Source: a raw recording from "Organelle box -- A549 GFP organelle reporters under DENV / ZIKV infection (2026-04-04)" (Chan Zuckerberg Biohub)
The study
Live A549 human lung adenocarcinoma cells, each well carrying one GFP-tagged organelle marker, were imaged in 3D on a spinning-disk confocal when uninfected, Dengue-virus-infected or Zika-virus-infected. For this marker there is one well per condition, with several fields each.

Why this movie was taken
It is one of nine uninfected control fields (well A1) for LAMP1, a lysosome marker, for comparison with the infected wells. Nobody chose it for what it shows, so it may be uneventful. Two grey panels show the same field. Left: GFP-LAMP1, a maximum projection that may not span the whole cell depth, reduced in size, gamma 0.7, fixed contrast; the brightest parts can saturate. Right: label-free phase reconstructed from brightfield, one plane. There is no nuclear or infection marker. Scale 0.352 µm per pixel. Only 5 frames, at 0, 6, 12, 18 and 24 h after the first; cells can move, divide or detach unseen between them. No correction for bleaching, drift or focus. Fields of one well may overlap and are not independent replicates.

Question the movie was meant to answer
Without virus, do the LAMP1 signal (amount, distribution) and the cells' number, shape and appearance in phase change over 24 h, and if so how?

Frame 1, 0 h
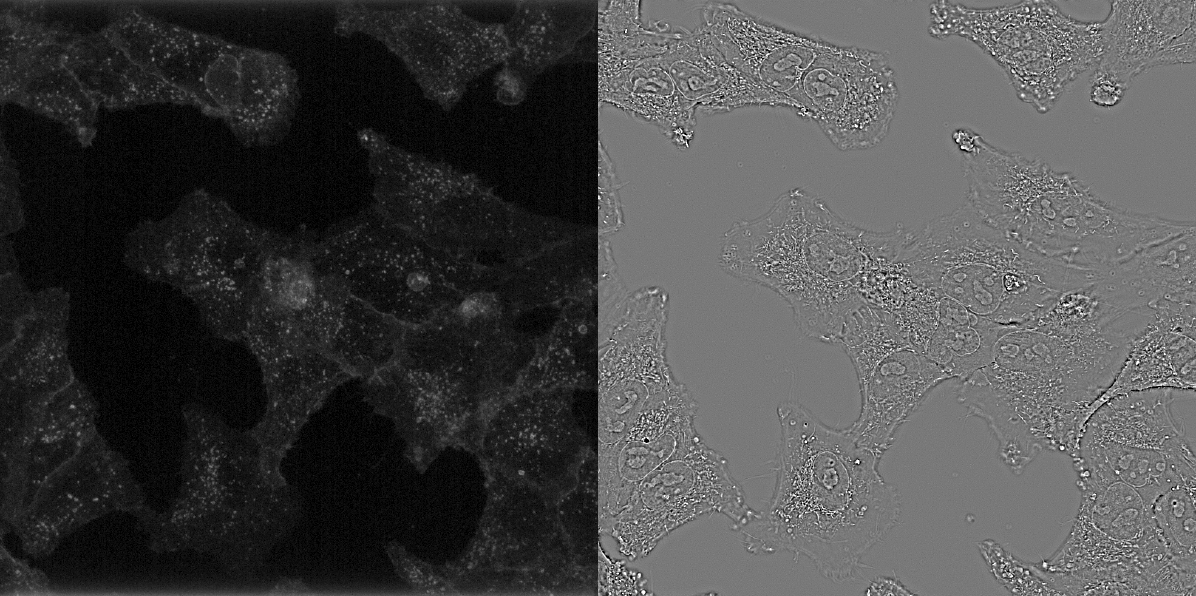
These A549 cells are in a sub-confluent, spread and growing state, each carrying a dispersed set of lysosomes. They form flat epithelial islands with thin margins facing cell-free substrate, so they have room to migrate and divide. In phase, most show smooth oval nuclei with prominent nucleoli, as expected of interphase cells making ribosomes.

LAMP1 is a heavily glycosylated protein of the late endosome and lysosome membrane. Other work shows that it leaves the Golgi and reaches lysosomes directly or by way of the plasma membrane, and that motors on microtubules move lysosomes between the cell centre and periphery. Here GFP-LAMP1 marks many small, separate puncta through the cytoplasm, denser beside some nuclei. Fainter signal along cell edges and contacts probably reflects some LAMP1 at the surface, although overlapping membranes in the projection would add to it.

A few compact, granular bodies lie on or beside the islands, some with hazy, stronger LAMP1 signal. They may be rounded or dying cells, or debris; extra thickness alone could raise their signal.

Without virus, the next 24 h test how far growth, crowding and ordinary turnover alone alter lysosome abundance and placement, the baseline for judging infected wells. LAMP1 reports lysosomal membrane, not acidity or degradation.

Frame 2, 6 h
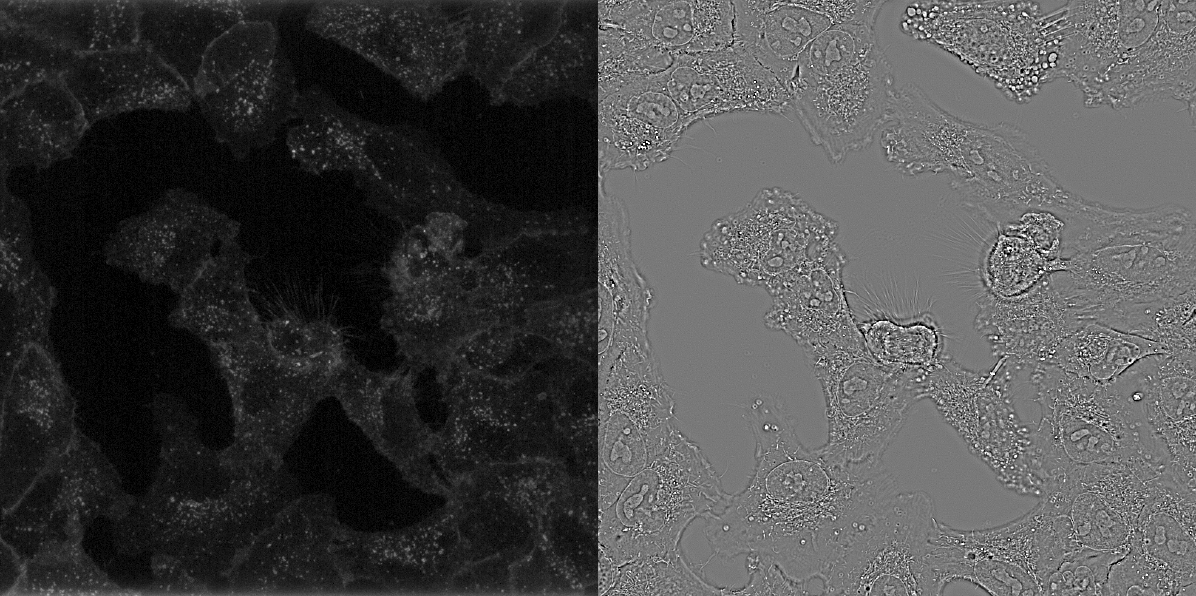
The islands are remodelling as cells migrate and change their adhesions. Cells have spread into the free substrate below the central island, while a cell-free gap has opened along its upper side, so contacts are lost as well as gained.

Along that gap two cells have rounded up, and both leave fine straight fibres, up to roughly 20 µm long, over bare substrate. These are probably retraction fibres, membrane tethers left at old adhesion sites. One cell is about 24 µm long and notched at mid-length, with LAMP1-poor zones in both halves and no interphase nucleus in view, which fits a cleavage furrow in late mitosis; chromosomes are not clearly resolved. The other is round with an irregular, LAMP1-hazy body against it, and could be mitotic, detaching or beside a dying neighbour. Fibres alone do not decide, since in HeLa cells interphase detachment leaves them too [PMC10165398].

GFP-LAMP1 marks the notched cell's fibres clearly and the other's at most faintly. Overlapping cytoplasm cannot account for signal there, which strengthens the idea of a surface pool. Elsewhere lysosomes remain dispersed puncta with some clusters near nuclei, without a clear overall change in amount. Two cells look coarsely vesicular in phase without matching bright LAMP1, so these may be lipid droplets or surface blebs rather than swollen lysosomes.

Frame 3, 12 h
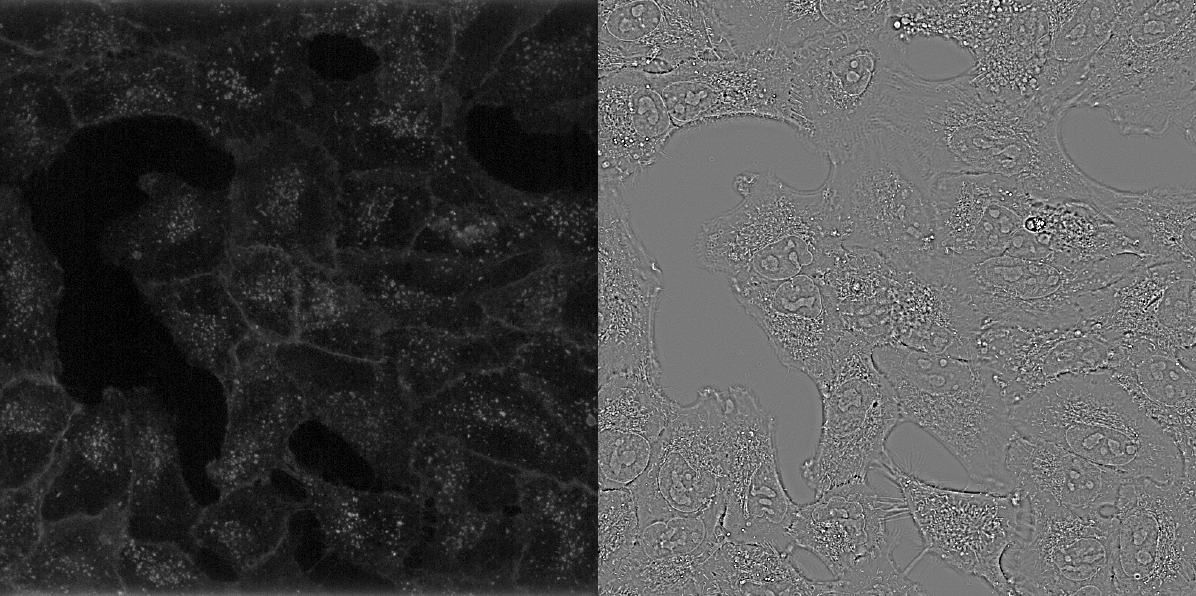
The cells are closing the sheet, now covering roughly 85% of the field against about 70% six hours earlier. They have spread across most of the gap above the central island and rebuilt contacts there, while the large gap on its left persists and a few smaller ones remain. In A549 and other epithelia, such closure usually combines crawling and spreading with division; how much each contributed is unresolved here.

Both rounded cells with retraction fibres are gone. Two flat, granular cells lie side by side near the notched one's place, separated by a LAMP1-marked border, which favours mitosis followed by respreading over death, though neighbours could have moved in. Near the other, two close interphase nuclei lie beside dark granules and hazy LAMP1, perhaps daughters next to a dying cell or engulfed remains.

A new cell has pulled in below the lower gap. Its edges are sharp, it has left straight fibres over bare substrate, and its granular cytoplasm shows no clear nuclear outline, so it may be entering mitosis, or merely retracting.

LAMP1 now outlines more cell–cell borders, probably because apposed membranes, each with some surface LAMP1, stand more upright where cells meet. Lysosomes remain separate puncta, often clustered by nuclei. More area carries LAMP1 because cells cover more substrate; signal per covered area is unchanged.

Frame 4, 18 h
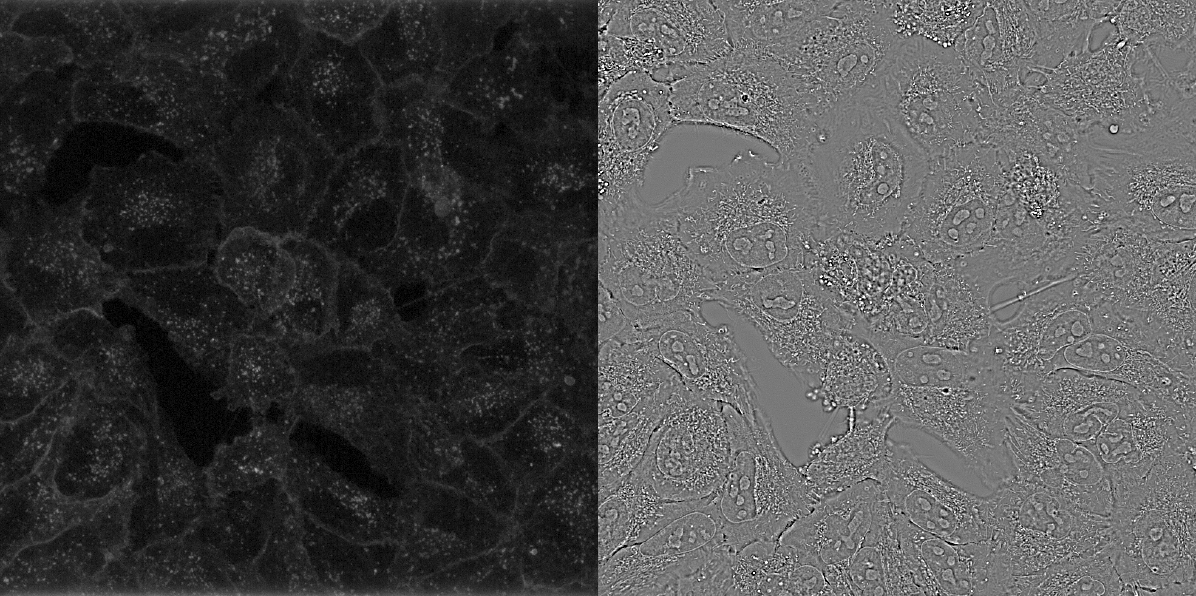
The sheet keeps sealing as cells spread from both sides of the remaining gaps. The leading cell of the central island has met its neighbours across the large left gap, dividing it into two smaller holes, and gaps along the top and upper right have mostly filled. The upper remnant keeps a smooth, concave margin, as expected of an edge under tension, so contraction may be assisting crawling; actin is not labelled.

Division is now the best reading of one event. Beside the lower hole, an elongated cell that had a single interphase nucleus has given way to two compact, granular cells joined by a straight, narrow bridge about 8 µm long. Both are fringed with blebs, neither shows a clear nuclear outline, and each has its own cluster of lysosomes. This fits recent cytokinesis with the daughters still tethered, although neighbours pulling apart cannot be fully excluded. The contracted cell seen below at 12 h is gone, and flat cells with interphase nuclei lie there, so it probably respread, perhaps after dividing.

Contact is also still being lost: a small opening has appeared right of centre, crossed by a straight, fibre-like strand. The granular pair I called flat at 12 h now looks more compact, with curved LAMP1-marked outlines, so stable respreading after mitosis is less certain.

Lysosomes remain separate puncta, often clustered near nuclei, with no clear change per covered area.

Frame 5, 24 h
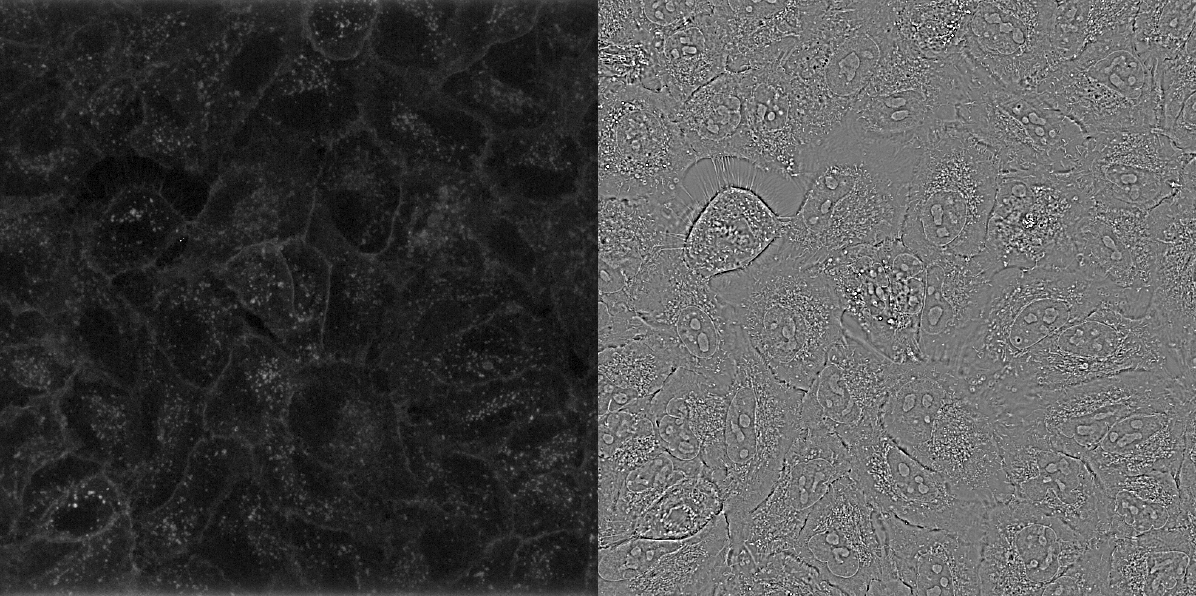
The cells have nearly completed the sheet. They have spread over both lower holes and the small opening right of centre, and two flat cells with interphase nuclei now lie where the bridged pair stood, as expected if those were daughters that respread. Only a few slits and one crescent remain open.

That crescent lies at the upper-left gap, where a broad, flat cell has contracted into a compact, sharp-edged body. Its fine fibres run to the neighbour's margin above, so it had probably spread that far before pulling back. Its smooth nuclear outline and nucleoli are gone, and a coarse band about 14 µm long lies in a LAMP1-poor centre, so condensing or aligned chromosomes in mitosis are the likeliest reading, though without a DNA label early death is not excluded. Its lysosomes are gathered into bright clumps beside that zone; another compact cell at lower left has similar clumps. Thickening and crowding could explain both.

The central granular pair persists with a sharper shared border, so the coarse cell looks more like a long-lived state than a passing mitosis. Several rounded outlines with nucleolus-like bodies lie within the pair, so some may be lobed or multiple nuclei rather than vacuoles.

Over 24 h without virus, recognisable nuclei roughly doubled, from about 22 to 47, while cover rose about 1.6-fold. The sheet therefore closed by gaining cells, not just by spreading: area per nucleus fell by about a quarter. LAMP1 per covered area stayed level, so LAMP1 per nucleus probably fell.

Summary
These A549 cells grow as an adherent epithelium that crawls, spreads and divides until neighbours meet, while lysosomes are spread through each cell by microtubule transport (known from other work). At 0 h flat islands faced open substrate and LAMP1 marked scattered puncta. By 6 h the cells had gained and lost contacts, and two cells had rounded up over retraction fibres, one notched like a dividing cell with LAMP1-positive fibres. By 12 h they had covered most of the gap above the central island, and another cell had contracted; at 18 h they bridged the large left gap, a single-nucleus cell had been replaced by a blebbing pair joined by a bridge, and a small opening appeared elsewhere. By 24 h they formed a nearly continuous sheet with two flat nucleated cells in the pair's place, while one probably mitotic cell had contracted at the upper-left gap. Division is therefore well supported, though six-hour gaps hide the events and cells could also have entered from outside. Lysosomes stayed punctate throughout, often beside nuclei, while LAMP1 outlined more cell borders.

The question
Largely answered for this field. Cover rose from about 60% to 97%, and recognisable nuclei, counted by eye, from about 22 to 47, so cells changed from open, spread islands to a packed sheet with about a quarter less area each. Total LAMP1 signal rose about 1.6-fold because cells covered more substrate; signal and puncta per covered area stayed nearly level, although the brightest puncta became about a quarter fewer. LAMP1 per nucleus thus probably fell by about a quarter, though bleaching, focus, thickness and incomplete depth could alter this. Most lysosomes kept a dispersed or perinuclear pattern, and LAMP1 marked more borders from 12 h onward. Phase showed a few rounded or coarse cells but no widespread death. Two other uninfected fields of this well, which appear to overlap each other, also filled in, but their LAMP1 per covered area fell by about 20–25%. A level or modestly falling signal therefore belongs to the uninfected baseline, whether from biology or imaging.

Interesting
1. LAMP1 marks fibres around a rounded cell at 6 h, more faintly at 24 h, and cell borders throughout, more of them from 12 h. This suggests a plasma-membrane pool, perhaps enlarged by overexpression; in HeLa cells most new LAMP1 passes through the surface [PMC13193097]. Fairly confident of the signal, less of its cause. Stain unpermeabilised cells for LAMP1's luminal domain, including untagged A549 cells.

2. Coarsely granular cells at 6 h, and a central pair at 18 and 24 h, lack equally coarse LAMP1 signal. They could hold lipid droplets, non-lysosomal vacuoles or surface blebs, and in the central pair some outlines look like lobed or multiple nuclei, perhaps after a faulty division. Moderately sure of the mismatch, but phase is one plane and identity across frames is uncertain. DNA, lipid-droplet and membrane dyes with frequent imaging would separate these.

3. At 24 h the contracted cell and a compact lower-left cell have bright LAMP1 clumps beside a LAMP1-poor centre. In other cells lysosomes disperse in early mitosis and recluster in telophase [PMC8414588], so clumping in a cell that looks mitotic but undivided would be unexpected; exclusion by the spindle and chromosomes, stress or thickness could produce it. Low confidence, two cells. Image a chromatin marker and a caspase reporter every few minutes, measuring LAMP1 in full 3D.

